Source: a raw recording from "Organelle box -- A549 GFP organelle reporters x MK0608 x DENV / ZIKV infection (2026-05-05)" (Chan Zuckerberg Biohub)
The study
Live human lung adenocarcinoma cells (A549) carry one GFP organelle marker and one mCherry virus reporter. They are uninfected or infected with dengue (DENV) or Zika virus, with MK-0608, an inhibitor of viral genome replication, or its solvent DMSO.

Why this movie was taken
It is one of 16 fields of the uninfected, DMSO (vehicle) condition, a control without virus or drug. The other uninfected well with this marker (B3) received 30 µM MK-0608. Top left: GFP-SEC61B, an endoplasmic reticulum marker (maximum projection, possibly not the cells' whole depth). Top right: label-free phase, one plane. Bottom left: mCherry pAL40, a DENV infection sensor; from general knowledge, such sensors are anchored in the endoplasmic reticulum and move into the nucleus once cut by the viral protease. Bottom right: merge, GFP green, mCherry magenta. Spinning-disk confocal, 0.353 µm per pixel. There are only 4 frames, at 0, 6, 12 and 18 h after the first, so cells may move, divide or detach unseen. Display contrast is fixed, with gamma 0.7; the brightest parts can saturate. Bleaching, drift and focus are uncorrected. Fields of one well may overlap and are not independent replicates.

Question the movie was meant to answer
Without virus or drug, do the endoplasmic reticulum marker, the sensor's distribution, and cell shape and number change over 18 h, and if so how?

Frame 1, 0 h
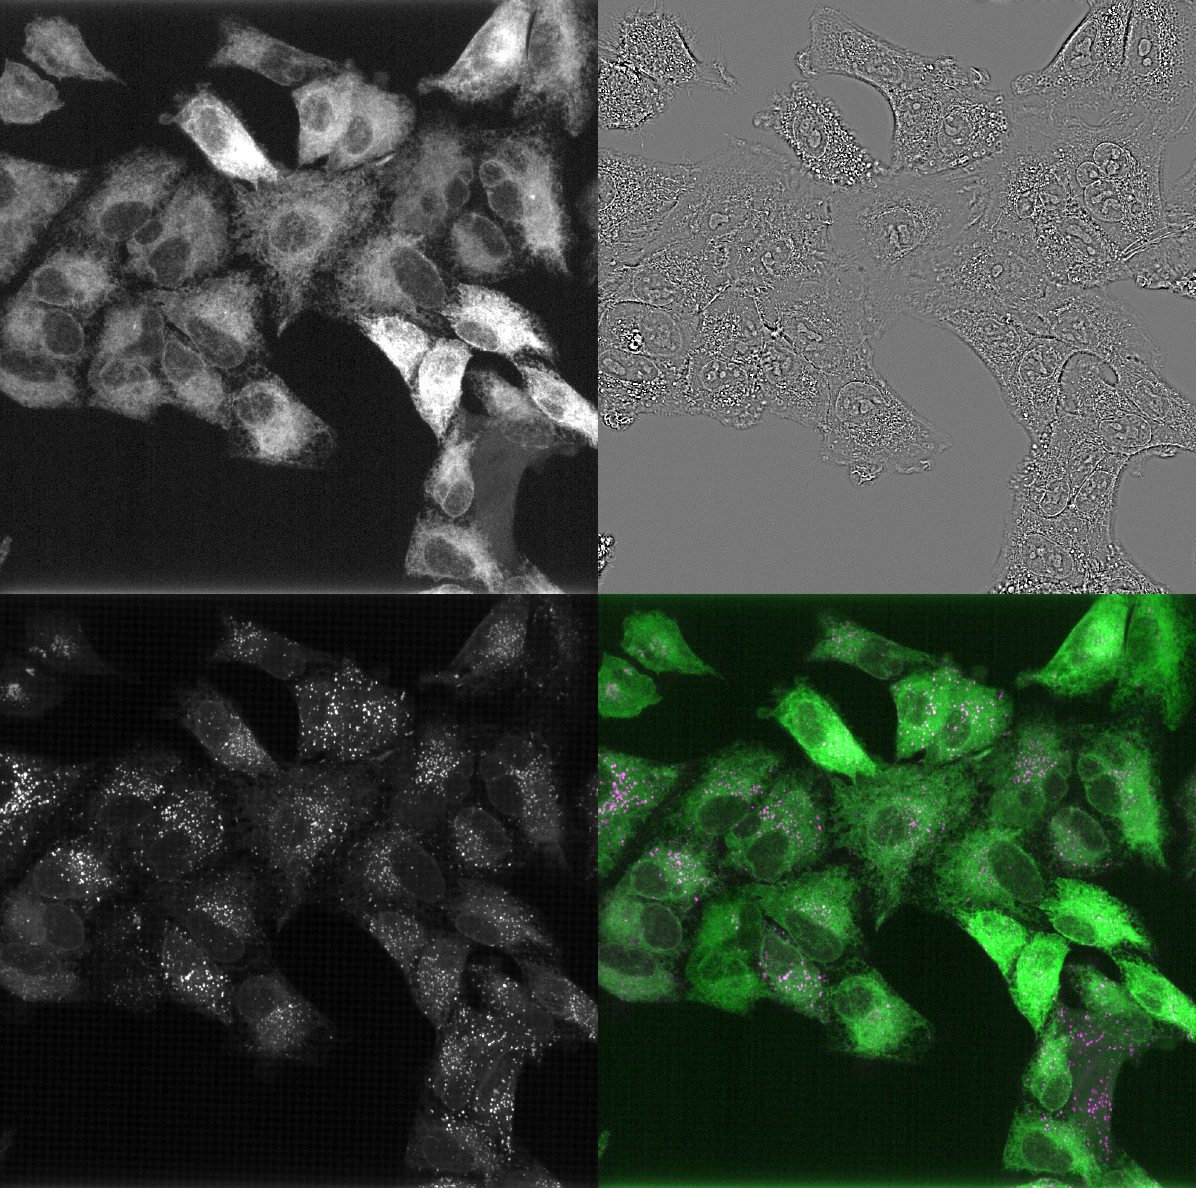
These A549 cells are uninfected lung adenocarcinoma cells in vehicle, so the movie asks how their endoplasmic reticulum (ER) and sensor behave without a viral challenge. SEC61B is a subunit of the translocon, through which new secretory and membrane proteins enter the ER. Its GFP tag traces a mesh that thins toward the cell edges and continues into the nuclear envelope, seen as rims around darker nuclei. Flaviviruses remodel this same membrane to replicate, and their protease should cut the sensor free to enter the nucleus.

At 0 h the sensor looks uncut: diffuse mCherry over a typical nucleus is a little under half that of the nearby cytoplasm, with a faint nuclear rim. A few nuclei carry more, but there SEC61B is raised too, so much of it is probably ER above or below them. Many bright puncta, often clustered beside the nucleus, are probably lysosomes or autophagic bodies, since mCherry fluorescence persists in lysosomes (PMC3931630), but aggregates are possible. Infection cannot explain them here.

The cells lie flat in loose islands with open space to spread or divide into. Phase shows clear nucleoli and granular cytoplasm, and no obvious rounded mitotic cells. GFP level varies widely between neighbours. One spread patch has puncta but only weak, diffuse GFP; phase shows two nuclei in it, so it is either two adjoining cells or one binucleate cell. Several other cells show two or more rim-bound nuclear compartments, from lobed nuclei, a faulty division or overlap.

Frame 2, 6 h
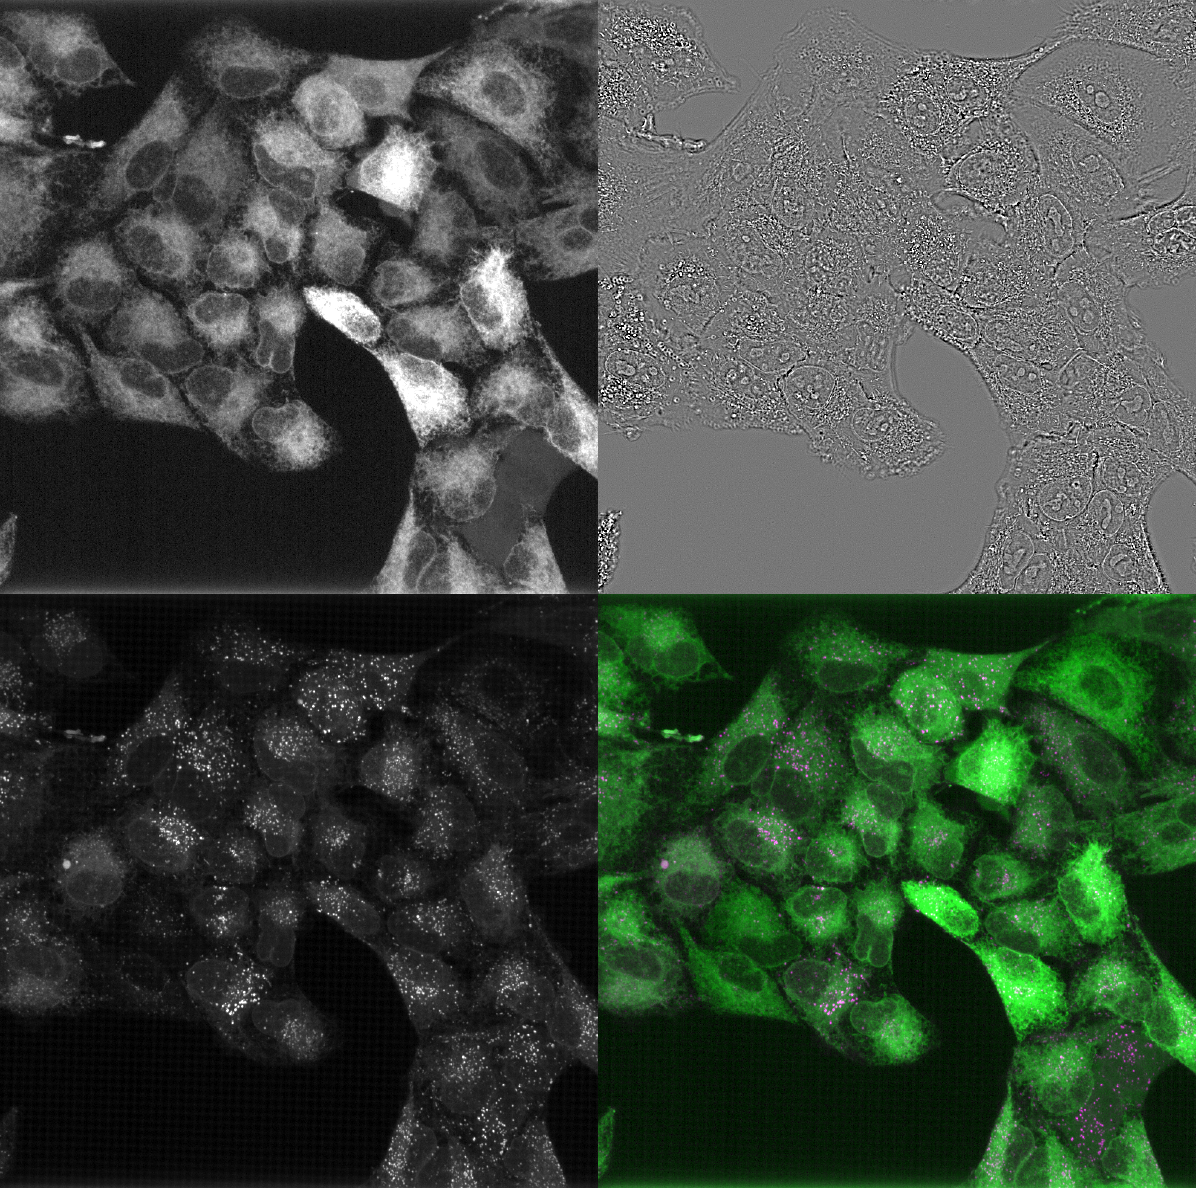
The cells have moved, spread and probably multiplied over these 6 h, while their ER and sensor keep the resting pattern. The loose islands have merged into a more continuous sheet: cells fill the gap in the upper part of the group, and smaller cells pack its centre. I count roughly 43 cells against about 35, but neither frame shows a clear mitotic figure, so division and arrivals from outside the field cannot be separated. Along the remaining open space, some cells stretch between neighbours with smooth, concave edges, which suggests contractile tension against their adhesions.

SEC61B still traces mesh and nuclear rims, often denser around the nucleus in the compact cells; that probably reflects thicker, less spread cytoplasm rather than more ER. Nuclei are also changing shape. The cell at the tip bordering the lower inlet can be recognised from 0 h: its oval nucleus is now two-lobed in SEC61B, with dense ER beside the indentation, although it remains one cell. Lobing can therefore arise without a completed division, perhaps because crowded cytoplasm or the cytoskeleton presses on the nucleus.

Most mCherry stays outside nuclei and in puncta, with no sign of the nuclear entry expected after viral cleavage. The weak-GFP patch keeps both traits and its two nuclei, so its low marker level looks stable. The puncta-rich cell beside the tip cell and two mCherry-poor cells nearby can also be matched; most others cannot.

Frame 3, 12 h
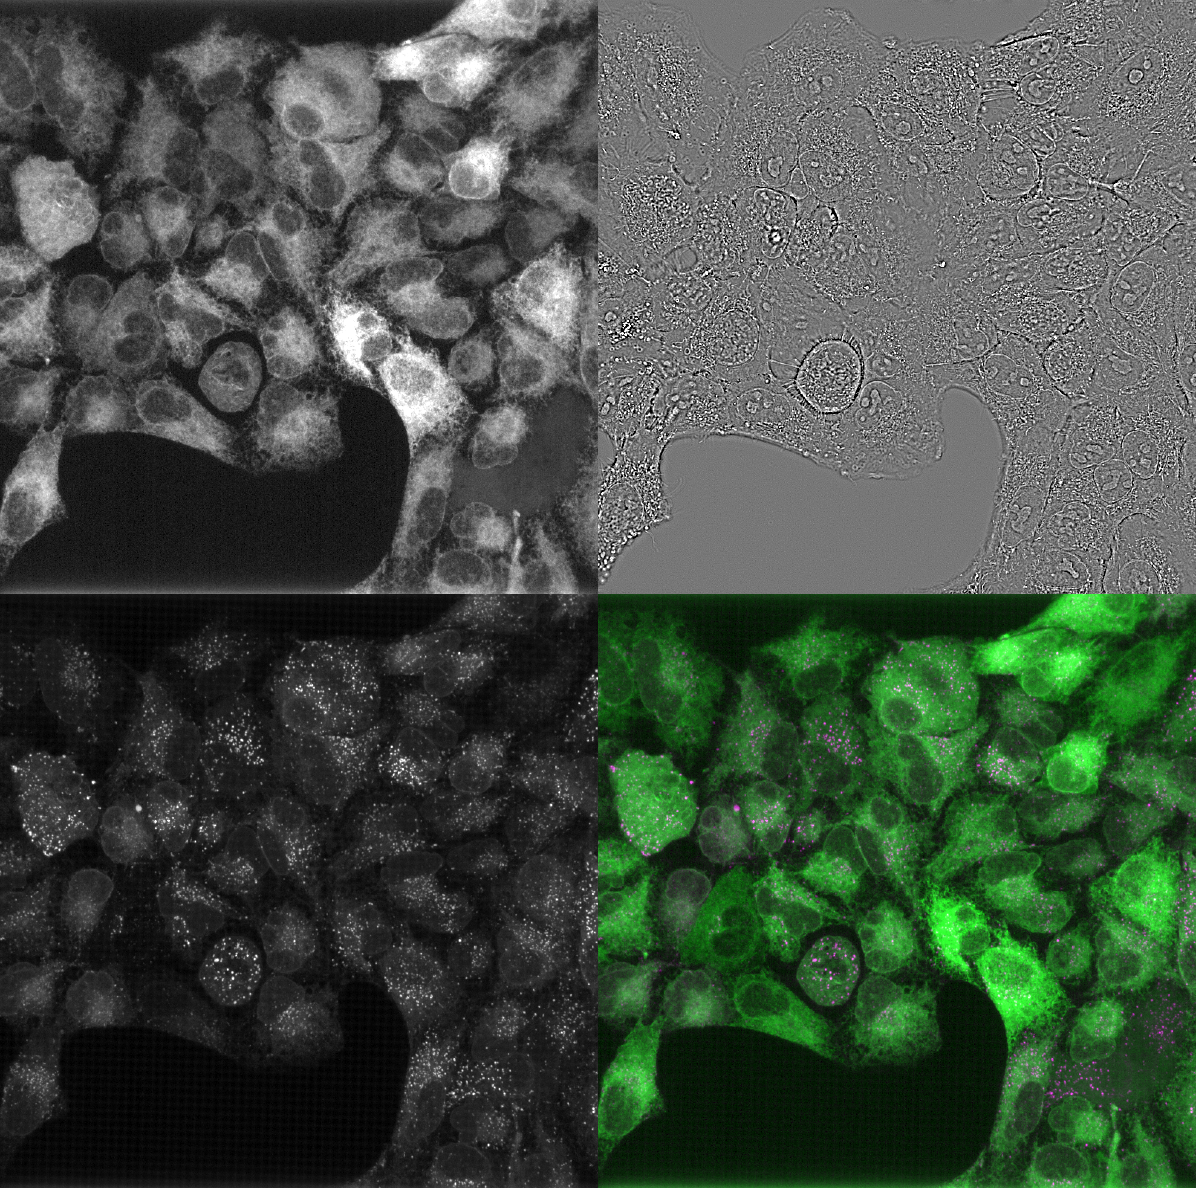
The population is now visibly dividing. The puncta-rich cell that lay beside the tip cell at 0 and 6 h has probably rounded up: a round cell now sits there, pulled away from its neighbours, with retraction fibres in phase, as expected in mitosis. Its smooth nuclear rim is gone, and SEC61B is excluded from an irregular central region, probably condensed chromosomes and spindle after the nuclear envelope broke down. Its mCherry puncta are scattered through the cell instead of clustered beside a nucleus, so this spread reflects mitotic reorganisation, not sensor cleavage. It makes division a likely contributor to the rising count, now roughly 54 cells, although arrivals still cannot be excluded.

A larger SEC61B-bright cell near the left border also has scattered puncta and no single clear nucleus, only small rim-bound compartments toward one side. It may be leaving an abnormal mitosis, which one frame cannot prove. Elsewhere lobed or multi-compartment nuclei are now common, often with dense ER in the indentation.

The sheet has closed much of the space on its right side and in the narrow inlet below its centre; the remaining lower edge is still smoothly concave. In interphase cells SEC61B keeps its mesh and rims, and nuclear mCherry is no higher relative to cytoplasm than at the start. The brightest puncta have dimmed while the diffuse signal has not, so less of the sensor signal sits in puncta. The weak-GFP patch persists, supporting a stable difference in expression.

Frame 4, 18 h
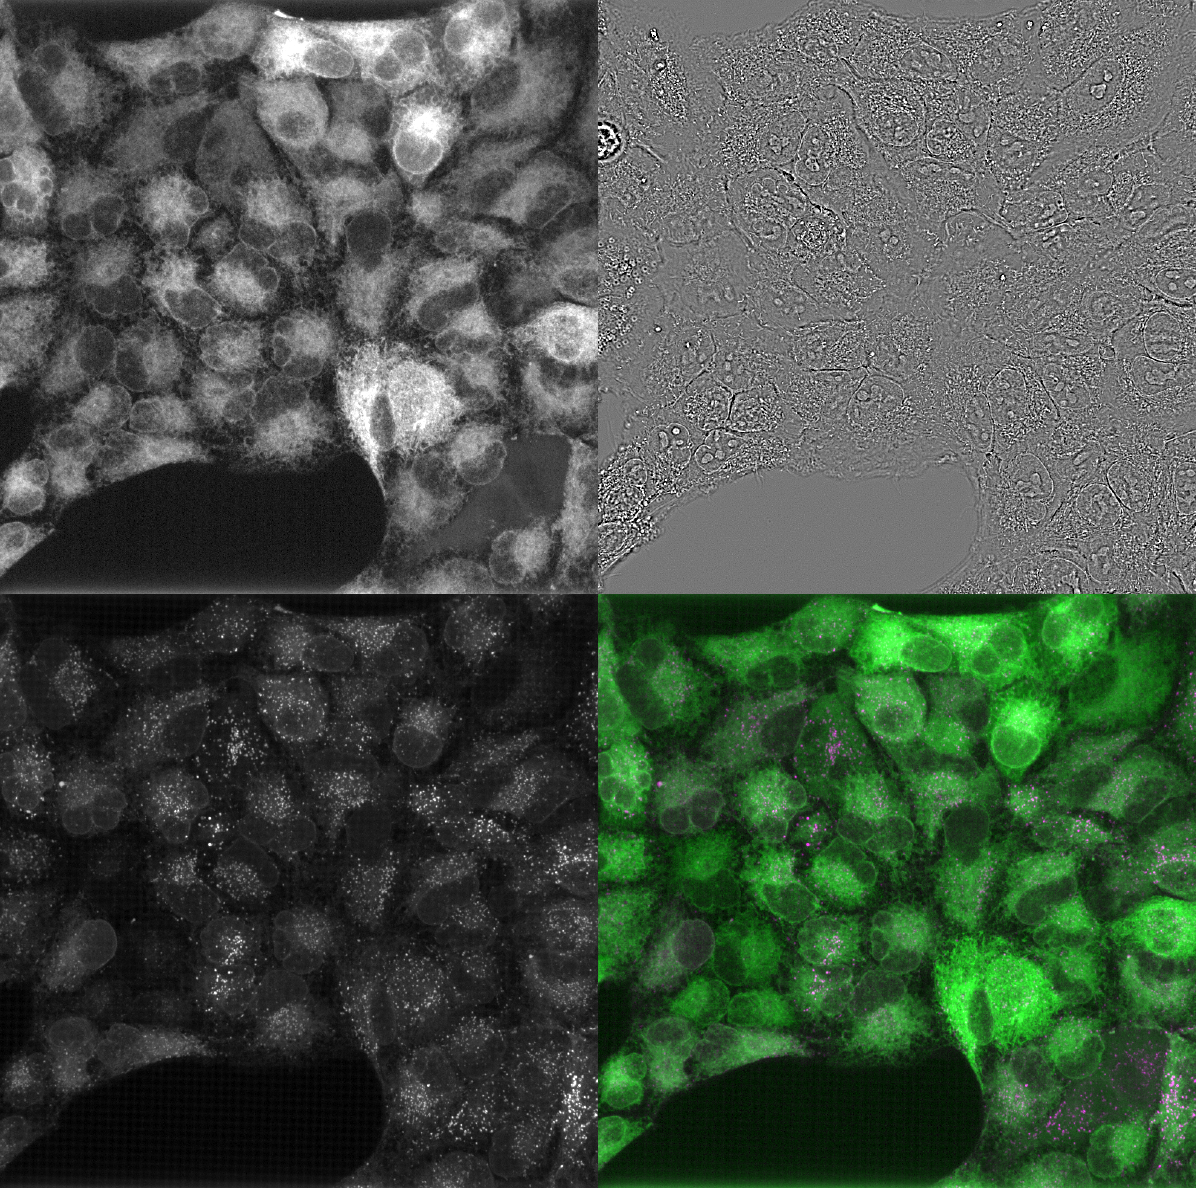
The dividing cell has probably completed mitosis: two compact cells now flank its former position, both carrying similarly bright mCherry puncta. Each again has a SEC61B-lined nucleus, so the nuclear envelope and ER mesh have re-formed. The sensor also gives a lineage hint. The two mCherry-poor neighbours present in this area since 0 h have become about four, some side by side, which suggests inherited low expression, although the divisions themselves went unseen. With roughly 60 cells against 35 at the start, division now looks like a major source of the denser sheet.

Not every nucleus is normal. Where the SEC61B-bright cell lay at 12 h, a cell at the left border, probably the same one, holds at least six rim-bound compartments, as after a failed or abnormal mitosis. Many other cells have lobed nuclei wrapped around dense ER.

Cells have filled the notch in the lower gap, where thin, granule-poor lamellae reach its edge, and spread into the upper space. A round, highly refractile body at the left border has no matching outline in SEC61B or mCherry, so it is more likely a dead floating cell or debris than a mitosis.

SEC61B keeps its mesh and rims, and the weak-GFP patch persists with two nuclei. A few nuclei carry faint mCherry, as in every earlier frame, mainly where SEC61B also lies over them; no broad nuclear shift has appeared. The brightest puncta are dimmer again, while diffuse mCherry is not.

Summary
These uninfected A549 cells show the resting state against which infection would be judged. SEC61B, a subunit of the protein-import channel, marks the ER mesh and the nuclear envelope continuous with it. The uncut sensor should stay with ER, and at 0 h it is mostly outside nuclei, with many bright puncta that are probably lysosomal. By 6 h, cells had moved and spread from loose islands into a more continuous sheet. By 12 h, they had narrowed the open space, and a puncta-rich cell, traceable to the same site at 0 and 6 h, was rounded, with its nuclear rim gone and SEC61B excluded from its centre, as expected in mitosis. By 18 h, two compact cells with similar puncta and re-formed rims lay there, probably its daughters. Cells had also filled the notch in the lower gap, which kept a smooth, concave edge. ER mesh and nuclear rims persisted in interphase cells, alongside large differences in expression, while nuclei became more often lobed and the brightest puncta dimmed.

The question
The movie answers it partly. Cell number rises, from roughly 35 at 0 h to 43, 54 and 60, and the covered area from about 72 to 88% of the field. That is close to one doubling per day, near the 22 h reported for A549 (PMC1368995), so division could explain most of it, but arrivals remain possible and the counts are by eye. Many cells become smaller and more tightly packed, while those at the edges stretch. SEC61B keeps its mesh and rims, looking denser around nuclei in compact cells; total ER was not measured. The sensor shows no nuclear shift: in 17 to 23 cells per frame, nuclear mCherry stays near 0.45 of cytoplasmic, and higher values occur mainly where SEC61B also lies over the nucleus. This agrees with uninfected cells carrying a similar sensor (PMC9640912). What does change is the puncta: their share of the signal falls from about 18 to 12% while diffuse mCherry does not fall. Two other vehicle fields and two MK-0608 fields also show the falling share, so neither virus nor drug is needed. Turnover, dilution by division or partial bleaching could cause it. Six-hour gaps hide shorter events, and without infected wells this gives only a baseline.

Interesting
1. Sensor level and puncta may be inherited. The probable daughters share the bright puncta of a mother seen at 0, 6 and 12 h, and two mCherry-poor cells present from 0 h become about four. Confidence is fairly high for the pair and moderate for the mCherry-poor group. Imaging every 10 minutes with tracking would test this, and a lysosomal dye would identify the puncta.

2. One spread patch, with two nuclei in phase, keeps mCherry puncta but only weak, diffuse GFP without a clear ER mesh. It is two cells or one binucleate cell, and similar weak-GFP areas occur in another field of this well. GFP-SEC61B may have been silenced or lost, leaving autofluorescence or free GFP. Its persistence is fairly certain, the cause is not. Spectral imaging, sorting and regrowth, and SEC61B staining could separate these possibilities.

3. Many cells show two or more rim-bound nuclear compartments; they appear in every frame and look commoner by 12 and 18 h. One edge cell's nucleus went from oval to two-lobed by 6 h without the cell dividing, so at least some are lobed nuclei rather than failed cytokinesis. A cell at the left border at 18 h, with at least six compartments, looks more like an abnormal mitosis. Similar nuclei occur in other vehicle and MK-0608 fields. Z-stacks with DNA and membrane dyes, and tracking, would separate these routes. It matters because such shapes could confuse automated scoring of nuclear sensor.

